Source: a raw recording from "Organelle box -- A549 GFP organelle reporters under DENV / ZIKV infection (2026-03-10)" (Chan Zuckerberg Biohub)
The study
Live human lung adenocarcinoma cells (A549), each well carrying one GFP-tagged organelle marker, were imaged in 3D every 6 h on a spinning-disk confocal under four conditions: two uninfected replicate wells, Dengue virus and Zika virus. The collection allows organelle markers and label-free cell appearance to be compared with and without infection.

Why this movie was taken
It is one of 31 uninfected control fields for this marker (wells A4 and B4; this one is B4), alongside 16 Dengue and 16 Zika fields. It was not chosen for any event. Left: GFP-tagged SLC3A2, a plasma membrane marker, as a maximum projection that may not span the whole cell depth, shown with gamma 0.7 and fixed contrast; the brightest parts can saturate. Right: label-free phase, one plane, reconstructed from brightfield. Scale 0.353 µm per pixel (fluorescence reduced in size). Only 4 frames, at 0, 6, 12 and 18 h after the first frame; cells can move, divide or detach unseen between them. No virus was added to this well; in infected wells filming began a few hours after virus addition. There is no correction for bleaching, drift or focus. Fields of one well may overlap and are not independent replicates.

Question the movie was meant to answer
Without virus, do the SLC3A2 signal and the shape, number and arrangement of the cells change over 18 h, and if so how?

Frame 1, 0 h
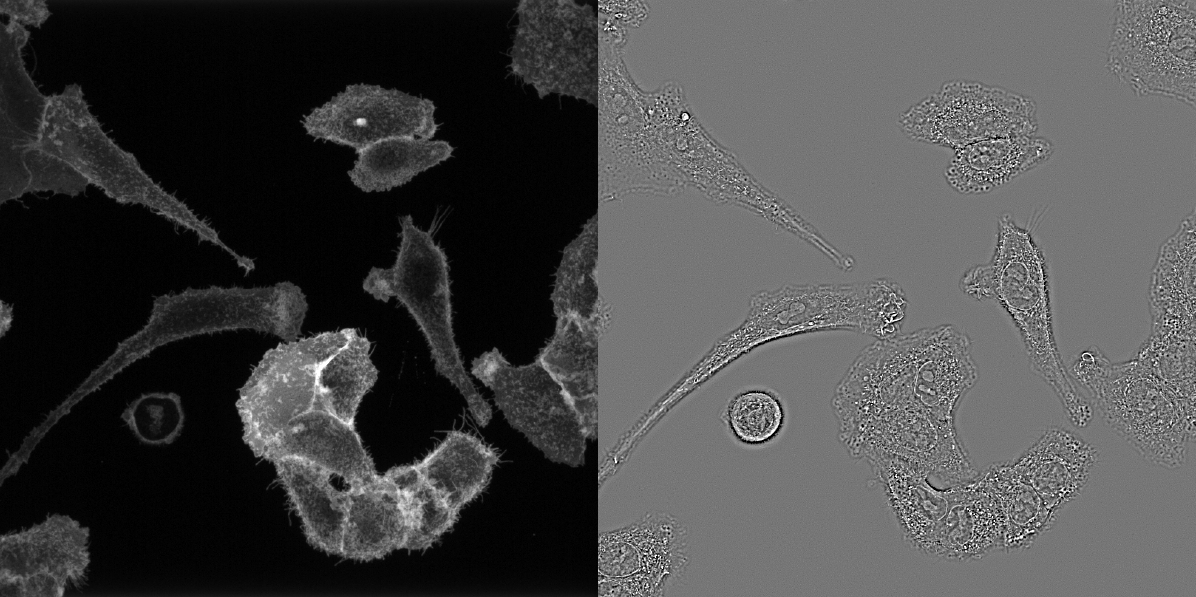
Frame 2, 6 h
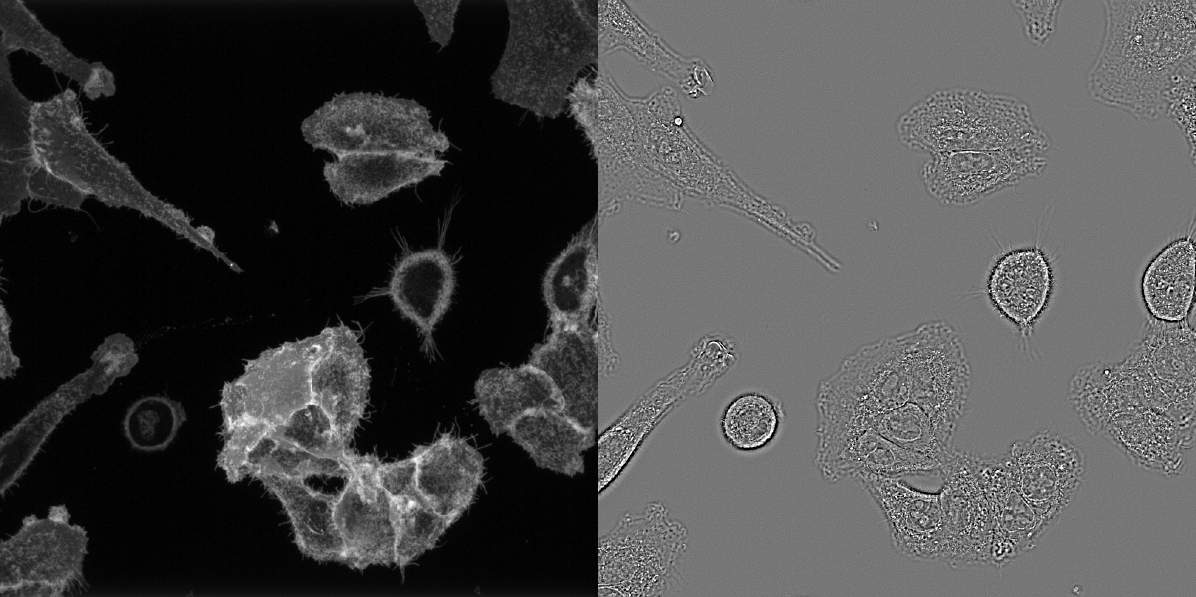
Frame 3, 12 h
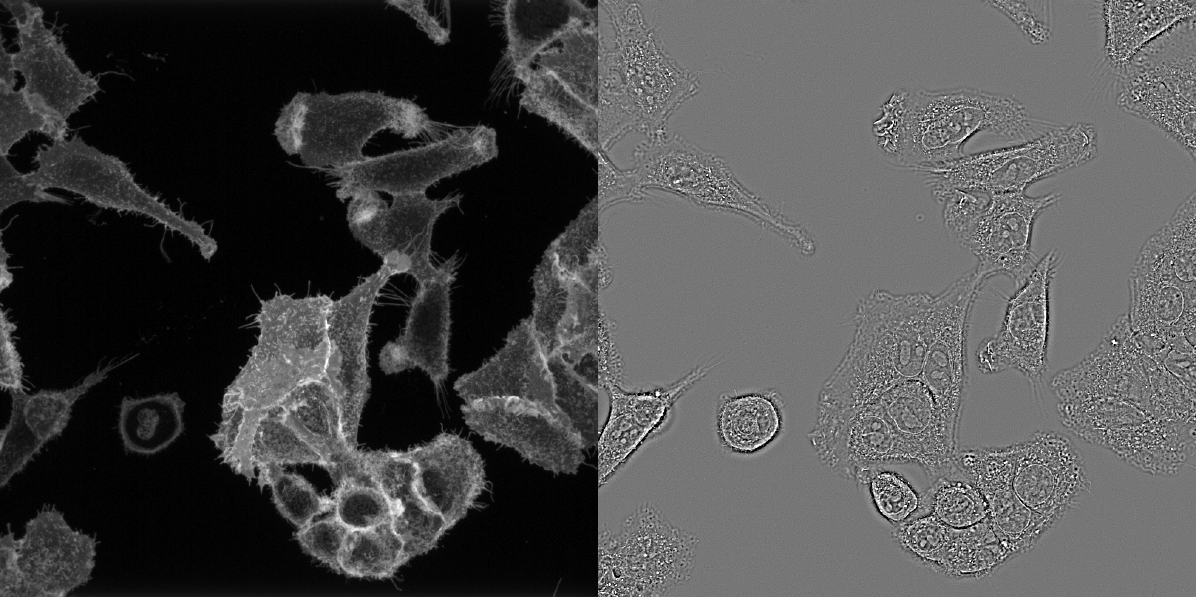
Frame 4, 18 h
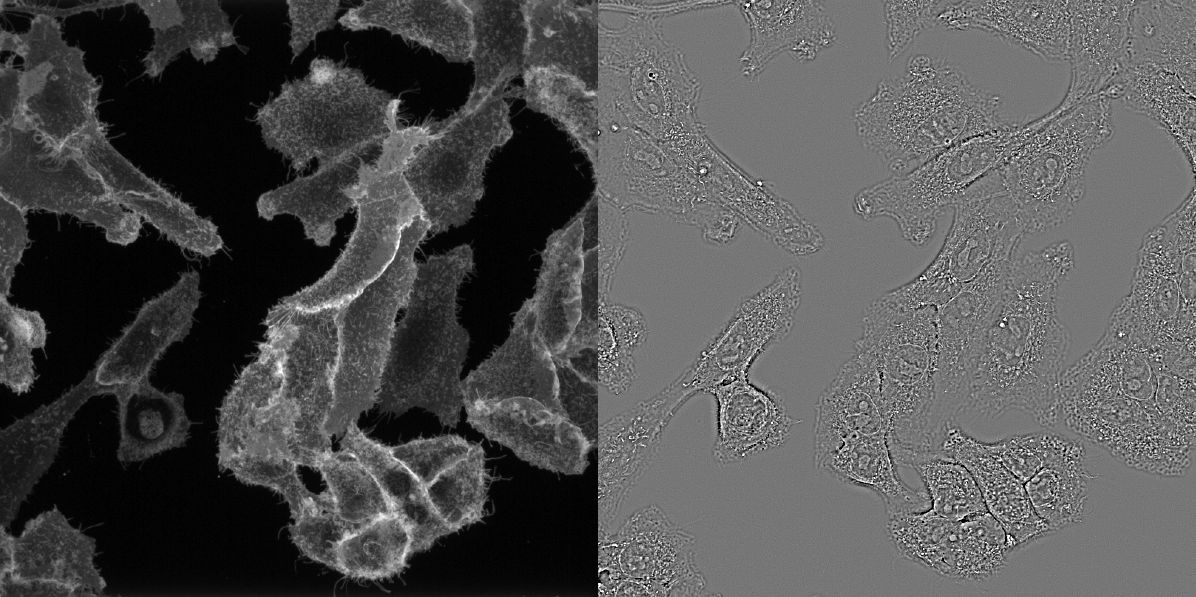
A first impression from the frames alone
A cell stays round and undivided for at least 6 h, keeps a lobed central SLC3A2 body, then respreads as a single cell. Seen: the cell is round at 0 and 6 h, angular at 12 h and spiky and spreading at 18 h. A lobed SLC3A2 body sits at its centre throughout. At 18 h this body still lies inside a dark, roughly circular zone. Known: normal mitosis takes about an hour, and endosomes and Golgi-derived membrane can gather around spindle poles or a single centrosome. Inference: one reading is mitotic arrest with exit without division (slippage), where membrane collects in the middle of a ring-like chromosome mass or nucleus. Alternatives are late attachment of a poorly adherent cell, or an engulfed body. Continuity across 6 h gaps is likely because the cell barely moves, but it is not proven.

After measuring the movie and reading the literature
Round cell with central membrane patch slowly flattens
One uninfected lung cancer cell was round in two pictures taken 6 h apart and flat by 18 h with no division seen, while a patch of a surface-membrane protein near its centre grew and brightened; whether the cell had been stuck in division, and whether the patch is inside the cell or on its underside, could not be tested.

What cannot be tested comes first: there is no DNA, Golgi, adhesion or mitotic marker and no z-stack here, so the cause of the rounding and the position of the body stay inferred. Everything below concerns 1 cell.

The observation holds. This uninfected A549 cell is round at 0 and 6 h, tall but cornered at 12 h and spread at 18 h; circularity is 0.81, 0.83 and 0.76 at the first three times. It moves only 2-3 µm in 12 h and no division is seen, so continuity is likely but not proven. The central body is present in 4 of 4 frames, and it grows: 44, 57, 75, 85 µm², with integrated signal from 4.2k to 15k, mainly after 6 h. Saturation, drift and bleaching do not explain this. Flattening into a limited projection depth could explain part of the gain, since the rim also brightens.

Mitotic arrest is not demonstrated. No chromosome plate or ring nucleus is visible in phase, but the texture test had no power. My first fibre count seemed to separate this cell cleanly from four rounded comparators; the repeat, with neighbours removed, separates it from 3 of 4 only, and those cells are brighter and not proven mitotic. A weakly attached cell that settles late is the better reading, about 60%; slippage about 17%. Being round at the first frame means poor attachment is itself assumed.

The body has two leading readings that I cannot separate. A juxtanuclear Golgi or recycling pool (about 35%) fits bright central SLC3A2 patches in some other cells and a report that the A549 Golgi stays intact without adhesion. Against it, the body is large and grows during spreading, and wild-type SLC3A2 was reported without internal accumulation. A contact pad of the lower membrane (about 37%) fits the growth and the 18 h match to the lamella: mean 26.5 against 24.5-25.0, with similar but slightly finer texture. Against it stand the dark annulus in every frame and the absence of pads elsewhere. An engulfed body is possible (about 12%).

The sequence recurs in 0 of 5 other movies. Of 42 automatically found hollow profiles, 4 are this cell and 1 other holds a small body; profiles include gaps and repeats, and the search missed one Zika-field cell. The record reports nothing and no paper was found.

So: a real single-cell event, probably ordinary slow spreading. The archive's z-stack and predicted nucleus channel would decide: signal at the glass means a pad, a nucleus beside the body means a Golgi pool, a ring nucleus around it favours slippage.

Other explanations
1. Mitotic arrest then slippage, about 17%. For: round at both 0 and 6 h, no division seen, central body, large oval outline in phase at 18 h. Against: no plate or ring nucleus visible (the phase texture test had no power), lobed body too large for a spindle pole, no drug. Decisive test (DNA or predicted nucleus channel) cannot be run here.
2. Engulfed cell or debris, about 12%. For: sharp two-lobed body and phase arcs at 12 h. Against: grows and brightens, no vacuole rim or refractile inner cell, entry not seen.
3. Different cell at 18 h or unseen division, about 6%. For: 6 h gap, a neighbour now touches it. Against: same place and same body in the same zone; the two cells at left at 12 h account for the two at 18 h.
4. Saturation, drift or display artefact, under 3%: excluded by the checks. Projection depth is a separate matter: it could turn a contact pad into an apparent internal body (reading b) and could inflate the growth, but does not create the round-to-spread change, which phase also shows.
(Percentages for rivals 1-4 and the non-mitotic reading describe the cell; those for a and b describe the body and overlap with them.)

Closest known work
Nearest opened: PMC13225716 (passages): A549 Golgi stays intact when cells lose adhesion. Same: cell line, non-adherent state, compact internal membrane. Differs: Golgi markers, suspended cells, not SLC3A2 and not one cell followed to spreading. Left as new: only that one live cell's central SLC3A2 patch grows as it spreads, of unknown location.
PMC3531403 (passages): HeLa, detachment moves caveolin-1 and integrin to a perinuclear compartment and they shuttle back on replating. Differs: other cargo and line; there the pool returns outward, here the patch grows.
PMC11490712 (passages): LAT1, partner of SLC3A2, at Golgi, ER and surface; knockdown and mitosis study, no such body.
PMC9418156 (passages): SLC3A2 traffics via Golgi; wild type showed no internal accumulation in their assay (against reading a).
PMC10822581 (passages): toroidal nuclei enclose cytosolic components; would fit slippage, but no SLC3A2 or long rounding. PMC8032240 could not be opened.
PMC10907354 (passages): entosis review, crescent outer nucleus and large vacuole.
Abstracts only: PMC6127727, Golgi disorganises on loss of adhesion in fibroblasts; PMC6274067, PMC7098889, mitotic slippage and its control.

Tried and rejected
Phase texture SD, body against annulus at 0-12 h (47 v 47, 44 v 44, 45 v 43): no difference; no positive control, so it neither shows nor excludes a ring nucleus; the 18 h value failed. First 18 h segmentation merged body and neighbour; replaced by a circular mask. First fibre count (3, 5, 7 v 17-44) was inflated by neighbours in the comparators; repeated with neighbour angles removed, three distances and two thresholds: target 0-2, 1-5, 4-10 at 0, 6, 12 h; comparators 1.3-19, 27-52, 53-71, 10-29. The clean split in the first count did not hold for one comparator. Automated hollow-cell search found the target in 4 of 4 frames but missed the Zika-field cell. Search for A549 mitosis duration gave nothing usable.

